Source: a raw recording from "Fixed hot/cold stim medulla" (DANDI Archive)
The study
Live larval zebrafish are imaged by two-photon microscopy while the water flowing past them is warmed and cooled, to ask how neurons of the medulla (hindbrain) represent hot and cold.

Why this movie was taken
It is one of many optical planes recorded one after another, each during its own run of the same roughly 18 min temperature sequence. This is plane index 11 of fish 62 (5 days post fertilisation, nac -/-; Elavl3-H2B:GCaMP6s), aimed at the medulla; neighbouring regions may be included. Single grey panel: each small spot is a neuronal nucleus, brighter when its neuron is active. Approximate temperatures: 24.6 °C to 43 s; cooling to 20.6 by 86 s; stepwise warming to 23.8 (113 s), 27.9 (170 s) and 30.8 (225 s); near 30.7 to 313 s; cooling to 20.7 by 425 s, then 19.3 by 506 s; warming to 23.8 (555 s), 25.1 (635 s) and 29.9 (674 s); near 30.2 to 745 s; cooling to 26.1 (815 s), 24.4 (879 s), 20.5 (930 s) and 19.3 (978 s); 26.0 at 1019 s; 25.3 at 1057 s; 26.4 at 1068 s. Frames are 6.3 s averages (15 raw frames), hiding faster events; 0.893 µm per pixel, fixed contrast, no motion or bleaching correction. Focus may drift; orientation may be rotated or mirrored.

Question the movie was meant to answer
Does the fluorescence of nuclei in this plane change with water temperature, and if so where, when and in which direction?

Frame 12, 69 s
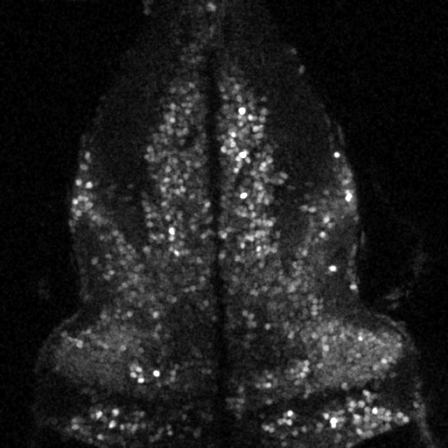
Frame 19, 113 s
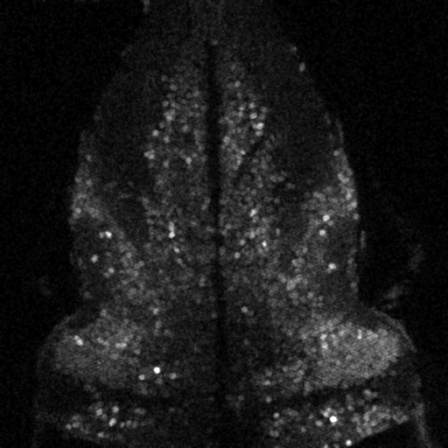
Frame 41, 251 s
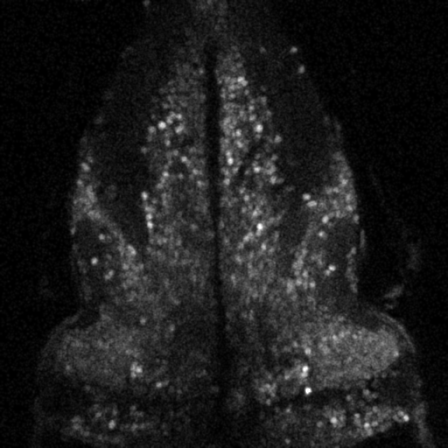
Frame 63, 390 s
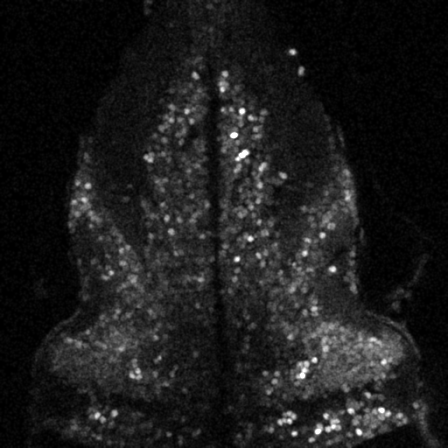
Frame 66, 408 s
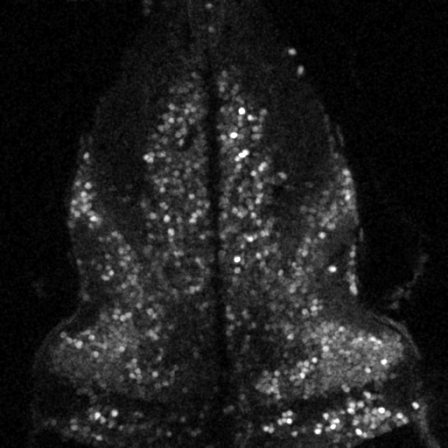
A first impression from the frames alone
Column pulses may follow a beat of about 19 s at several temperatures. The notes report a beat only for 547-635 s. Their event times suggest similar spacing elsewhere: 63, 82 and 101 s in the first cooling, then a less exact 126, 138 and 157 s; 911, 930, 942-949, 967, 986 and 1005 s in the last cold. The gap from 854 to 911 s is also about three beats. Other events break the pattern (477 to 490 s; 1055 to 1068 s), so any rhythm is intermittent. In other work, the zebrafish hindbrain turning oscillator has a slow, temperature-sensitive rhythm of this order, but its two sides alternate. Here both columns brighten together, so this would be a different slow motor or arousal rhythm. A cycle in the perfusion or heater is an equally serious possibility. The spacing is three averaged frames, so its precision is poor.

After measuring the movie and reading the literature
Hindbrain pulses are real; general beat is unproven
Nuclei on both sides of a young zebrafish's hindbrain flash together, but only one of the three proposed stretches clearly kept a roughly 19-second beat, and frames averaged over 6 seconds make even irregular flashes look spaced at 19 seconds.

The decisive tests could not be run: raw 0.42 s frames, tail, pump and full temperature records were unavailable. What follows concerns timing in 6.3 s averages; cause is untested.

Two medial columns of hindbrain nuclei, with a spinal-end group, brighten together. This is real: left and right follow each other at r=0.93. During the 547-629 s train 63% of 184 column nuclei rise by more than a fifth while lateral and cerebellar groups stay flat on average, and the same nuclear pattern returns at each of the five pulses (visible).

The claim is that such pulses keep a 19 s beat at several temperatures. One of three proposed stretches clearly does: the warm hold, 547-635 s, has a 19 s autocorrelation of 0.53 under every filter tried and survives a record-wide search. The first cooling is suggestive and counts against my sceptical reading: P 0.017-0.074 for the column mean, uncorrected, in a window picked by eye. The last cold does not pass (P 0.14-0.26). Nine of 12 listed events there and in the first cooling are column maxima.

Averaging could create the wider impression. Nineteen seconds is three frames; white noise has maxima every 3.00 frames, and simulated bursts without a beat have three frames as their commonest interval whether their mean spacing is 12, 19 or 28 s. In the movie three-frame intervals are no commoner than after shuffling (30% against 28%), and a sliding search outside the train finds nothing (P 0.62). Yet power is limited: strong bursts jittered by 3 s would be found in just 27% of such windows. A weak beat is therefore unproven, not disproved.

None of five other movies has significant 19 s autocorrelation in the hold. Plane 14 of the same fish, however, has five pulses there, each within one frame of these, and fast residuals of the two planes correlate at 0.30, above all 155 circular shifts. Within the train agreement is weak (P 0.09), and planes 0 and 17 do not share it. Some bursts are probably timed by the temperature programme; a hardware cycle remains open.

Pulses coincide with sub-pixel shifts of the whole brain. I infer body movement and motor-related bursts; focus may contribute.

The nearest known result is the 20 s hindbrain oscillator of PMC5608914, whose sides oppose each other. Here they are in phase, and their difference has no leading 20 s peak. At most one short in-phase train is left as new.

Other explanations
1. Intermittent neural beat of about 19 s at more than one temperature: about 8%. For: clear in the warm hold, suggestive in the first cooling, low power. Against: 1 of 3 stretches clear, no excess elsewhere, 0 of 5 other movies.
2. Perfusion, heater or temperature cycle timing the warm-hold train: about 15%. For: z14's five pulses within one frame of z11's; z11-z14 residuals r=0.30, 0 of 155 shifts as large; 0.30 also outside the train; fish 88 weakly shares timing (r 0.18, P 0.02) and peaks at 628 s. Against: r=0.34, P 0.09 within the train; z0 and z17 not shared (r about 0.01). Not excluded without logs.
3. Focus or motion produces the brightness change: about 5%. For: r=-0.56 with dy in the main movie, similar in z14 and z0. Against: lateral and cerebellar groups flat, recurring nuclear pattern. It may contribute.
4. Alternating turning oscillator: about 2%. Against: columns in phase; left-minus-right signal strongest at 57-119 s, no 20 s peak among the top five.

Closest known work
Nearest: PMC5608914 (opened): self-oscillating hindbrain population, period 19.9 +/- 4.8 s on the left-minus-right signal in 8 fish. Same: hindbrain, period. Differs: sides opposed there, together here; no sustained beat here.
PMC10171858 (opened): ARTR at 18-33 °C; left/right alternation rate rises with temperature. Differs: alternation, constant temperatures.
PMC8456632 (opened): bath temperature alters free-swimming bouts; interbout interval about 1-1.4 s. Behaviour only.
PMC4841782 and PMC3674334 (not opened, abstracts only): turning sequences; fictive swimming.
Left as new: at most one five-pulse in-phase train, in one plane of one fish with a partial echo in z14.

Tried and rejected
Four prominences; shuffle, permute-then-filter and phase-randomised nulls; five filter widths; left, right and spinal-end separately; modulo-3 phase (R 0.14-0.25, P 0.14-0.40); power test; PC1 (dominated by slow signals in three movies and by a 421 s brightening in z17); left-minus-right spectrum. Withdrawn from my first draft: counting 945 s as a missed peak (949 s lies in the stated range), "no comparable train" without mention of z14's five pulses, and the flat statement that nothing is present elsewhere. Pulse variability was largest in the 25 °C hold (SD 0.185); no temperature rule is claimed.

